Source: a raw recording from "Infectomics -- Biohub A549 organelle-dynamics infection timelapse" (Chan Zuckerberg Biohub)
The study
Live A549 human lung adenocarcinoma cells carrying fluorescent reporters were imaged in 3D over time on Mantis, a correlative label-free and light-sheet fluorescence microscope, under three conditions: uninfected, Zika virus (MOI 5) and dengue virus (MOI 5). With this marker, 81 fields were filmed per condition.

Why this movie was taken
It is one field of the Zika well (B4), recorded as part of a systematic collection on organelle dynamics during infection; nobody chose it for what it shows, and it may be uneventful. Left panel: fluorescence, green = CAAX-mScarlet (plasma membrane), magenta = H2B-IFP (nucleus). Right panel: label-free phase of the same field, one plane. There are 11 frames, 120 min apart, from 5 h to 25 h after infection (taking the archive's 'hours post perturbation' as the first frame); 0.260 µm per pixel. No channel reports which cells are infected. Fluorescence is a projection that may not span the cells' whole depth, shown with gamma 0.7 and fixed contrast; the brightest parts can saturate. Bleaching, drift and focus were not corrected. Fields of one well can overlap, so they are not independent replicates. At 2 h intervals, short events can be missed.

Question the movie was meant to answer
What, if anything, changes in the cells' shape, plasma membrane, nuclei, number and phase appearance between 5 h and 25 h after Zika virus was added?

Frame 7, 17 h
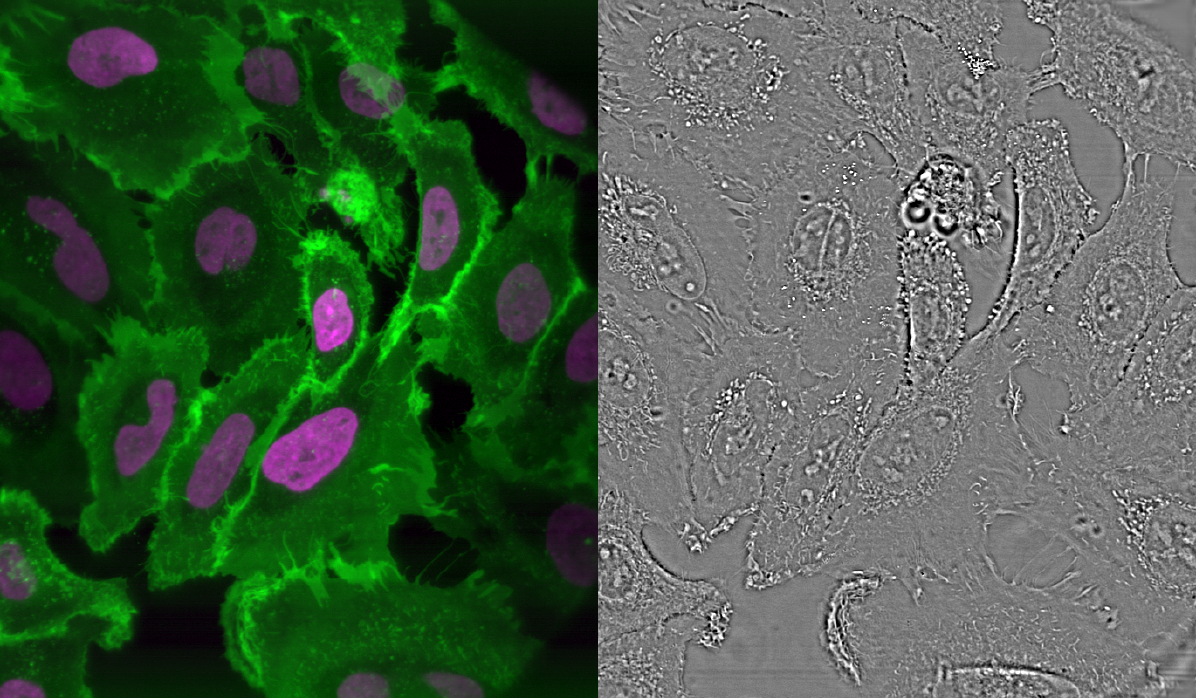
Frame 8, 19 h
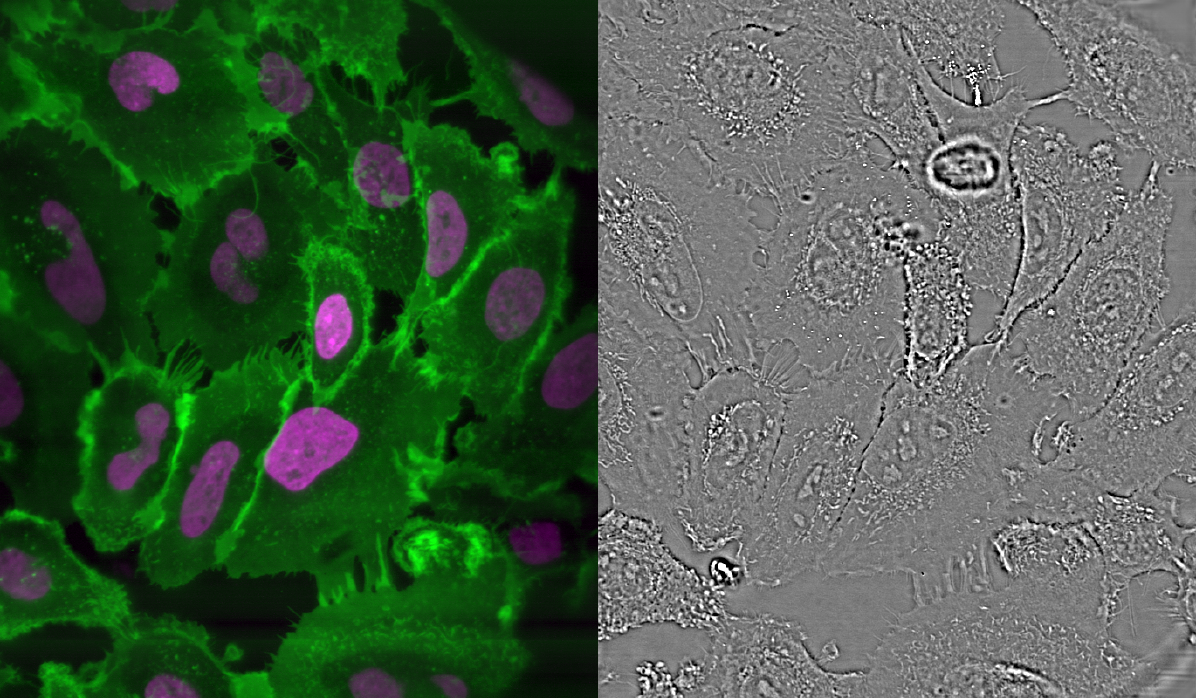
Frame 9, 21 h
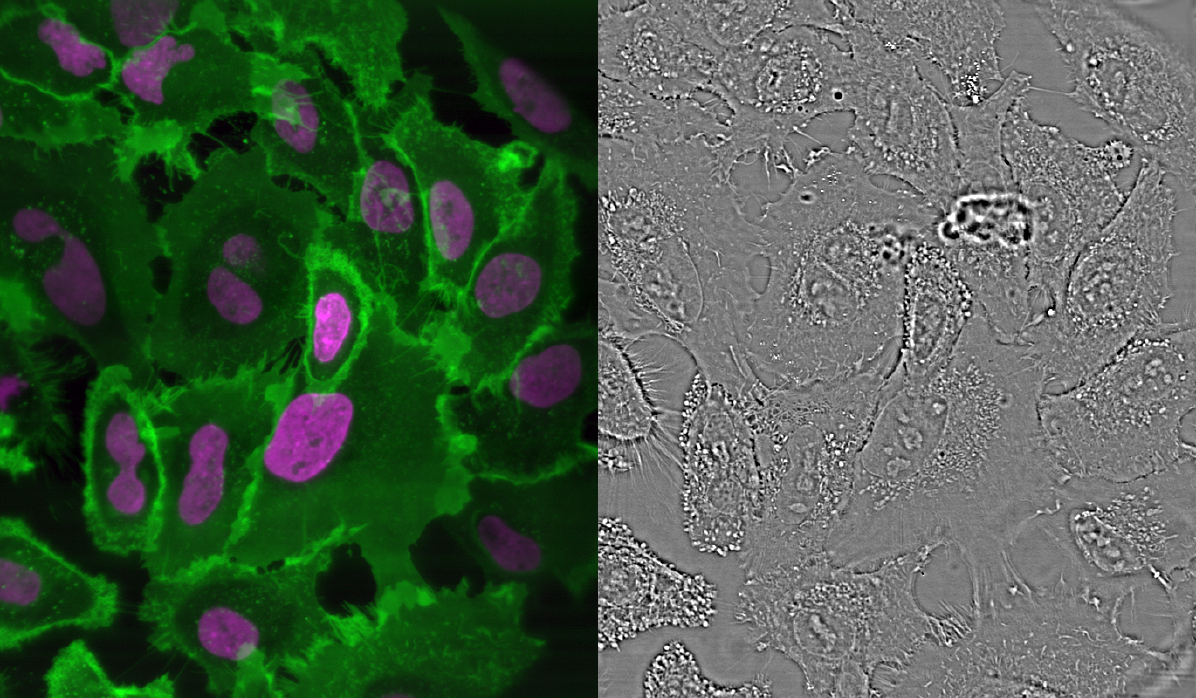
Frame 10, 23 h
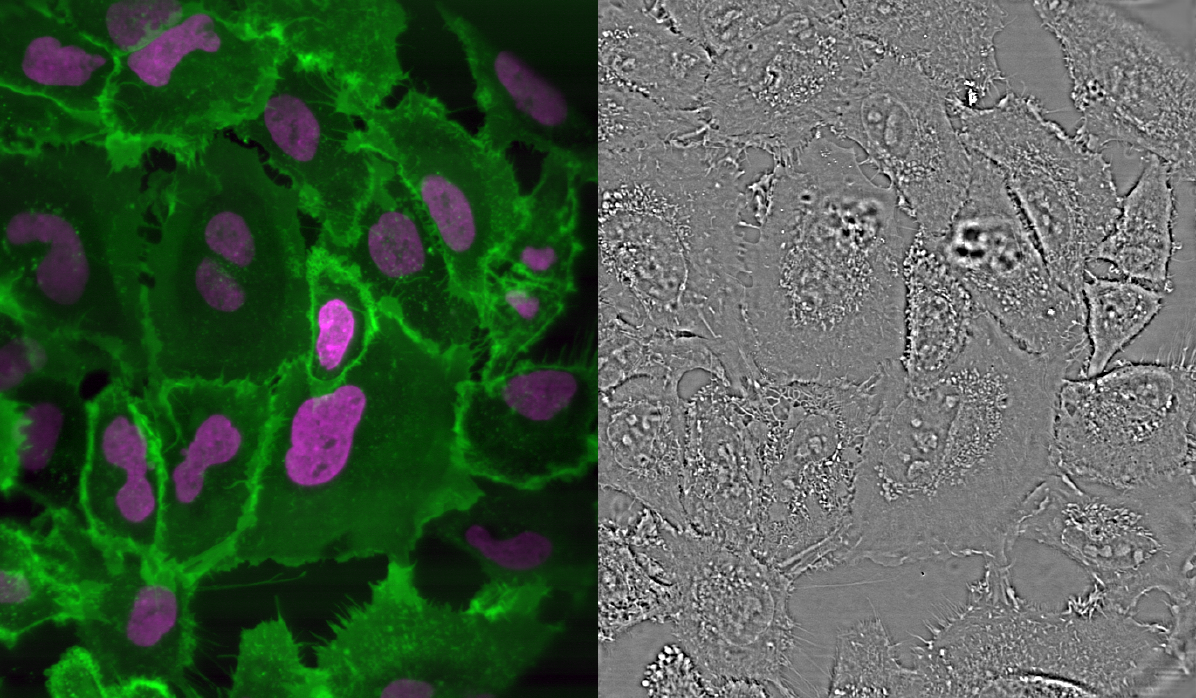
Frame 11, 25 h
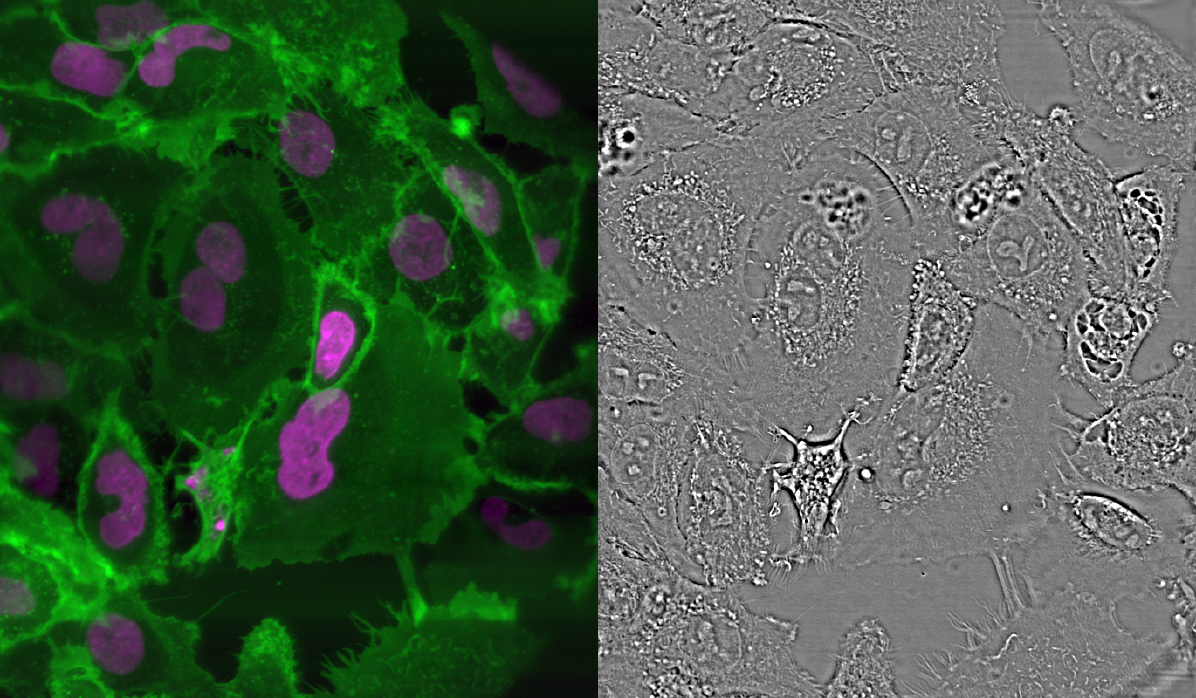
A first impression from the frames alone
A probable sister pair vacuolates together while both nuclei stay small. Seen: two small angular cells stand at 23 h where one cell with an oval nucleus stood at 21 h. By 25 h phase shows both packed with large vacuoles, and their nuclei remain about 45–60 µm², whereas earlier daughters were 150 µm² or more when first seen flat. Established: Zika can cause vacuolation in other human cells. Inference: matched timing in both sisters points to a state inherited from the mother (infection, ER stress or a damaged mitosis). A shared local cause is also possible. I saw no such packed cells in the three uninfected fields at 25 h, but that sample is small.

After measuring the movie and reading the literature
Newborn sister cells both fill with vacuoles
In a Zika-exposed culture, one cell divided and, within about four hours, both probable daughters showed large vacuoles around small nuclei; the cause is untested, and a single pair cannot show that they inherited the state.

The tests that inheritance needs were not available: no marker shows infection, ER or fluid uptake, only one frame follows onset, and concordance of sisters against neighbours was not scored across fields. What can be claimed is narrow: 1 probable sister pair in this movie became vacuolated together, against 0 such pairs in the five other movies opened.

A flat cell at the right edge kept a nucleus of about 230 µm² from 15 h to 21 h. By 23 h two small angular cells stood there with nuclei of about 50 µm² and retraction fibres between them, while neighbouring nuclei stayed accounted for. At 25 h both contained large phase-dark, bright-walled compartments. The first reader's observation is right.

Could the imaging have made it? Phase is one plane and is not projected, so projection did not create the vacuoles; but vacuoles above or below that plane could have been missed at 23 h or in other cells. Fluorescence is a projection that may miss depth. The pair's summed H2B was 59%, then 45%, of the mother's, so their nuclei may look too small. Daughters of the 11 h division were 154 and 175 µm². In the dengue field, nuclei of 83-95 µm² (three measured) were followed by four of 146-165 µm² two hours later, matched by position only. Small newborn nuclei also occur without virus.

The count does not establish a virus effect. Vacuolated cells are 2 of about 42 interior nuclei in three Zika fields and 0 of about 38 in two uninfected fields, effectively one event against none, from one well each. A cell in the dengue field is honeycombed around a large nucleus, so a small nucleus is not required. My automated scores did not separate vacuoles from debris: an uninfected field reached 7.0, against 8.9 and 7.3 for the sisters. Another pair in this movie had discordant fates: by 25 h one cell had a fragmented nucleus and the other an intact one. That is death rather than vacuolation, but it weakens a general rule.

Vacuolation under Zika is known: the nearest paper opened found it in 88% of infected neural progenitors, and myoblasts show it too. A549 can also vacuolate by a macropinosome route under a drug. I commit to virus-associated vacuolation at about 50%, with damaged mitosis and macropinosomes as the main rivals. Inheritance stays possible; the sisters touch, so a shared local cause predicts the same picture. What is left as new is a single paired case. No paper accompanies the dataset, and the searches showed no matched sister report.

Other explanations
(a) Damaged mitosis or failing newborn cells, independent of virus: about 25%. For: vacuoles appear directly after division and the nuclei do not re-expand. Against: uninfected newborns with small nuclei did not vacuolate, though few were followed. (b) Macropinosome-derived vacuolation, with or without virus: about 20%. For: A549 carry mutant K-Ras and can vacuolate this way under a drug. Against: no clear CAAX rim, weak because the fluorescence slab may miss the vacuoles. (c) Another stress or culture effect: about 5%. (d) Shared local cause: an alternative to inheritance under any of these; the sisters touch and lie beside a gap, so it cannot be excluded. (e) Coincidence: given exactly two vacuolated cells among about 42, a particular pair being sisters by chance is about 1 in 41, but this is post hoc and neighbours are not independent. (f) Optical artefact: under 3%; nearby cells are sharp in the same frame.

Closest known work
Nearest opened: PMC9555206 (passages): summarises vacuolation in Zika-infected HeLa cells, fibroblasts and astrocytes, and reports 217 of 247 (88%) infected neural progenitors vacuole-positive. Same: vacuolation under Zika. Different: other cells, and no lineage tracking in the passages read. Left as new: only one A549 pair vacuolated together after a division, with infection unproven. PMC7508361 (opened, passages): vacuolation, called paraptosis-like, in Zika-infected myoblasts; different cells. PMC13288479 (opened, passages): Zika and West Nile in A549, unfolded protein response and aggresomes that delay death; no match in the passages read. PMC9267113 (opened, passages): drug-induced macropinosome vacuolation in A549; a non-viral route. PMC5470047 (Monel 2017, the original Zika vacuolization report): tried, not in the open collection. PMC5180086 (not opened): Zika and mitosis abnormalities in neural progenitors. The first results of checks showed no report of vacuolation matched between sisters.

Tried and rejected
Whole-field phase-dark spot counts at 25 h were 104 (main), 31 and 72 (other Zika), 39 and 57 (uninfected), 134 (dengue); rejected as a vacuole measure because edges, debris and granules contribute and one Zika field is below both controls. The cluster score was also unspecific. Small nuclei as a Zika sign: rejected; uninfected field 001006 has two nuclei of 69-71 µm² at 15 h and a small-nucleus cell of 97, 123 and 139 µm² at 19, 23 and 25 h. Several automatic matches in a check merged nuclei or jumped to a neighbour and were not used. Vacuolated sisters in Zika field 002007: not found; cells there were granular or rounded and newborn daughters not vacuolated. Not done: full lineage scoring of all divisions, a bleaching correction from neighbouring nuclei, a specific vacuole detector and the three unopened movies; call and opening limits were reached. Not possible here: infection, ER or fluid-phase staining, and faster imaging.

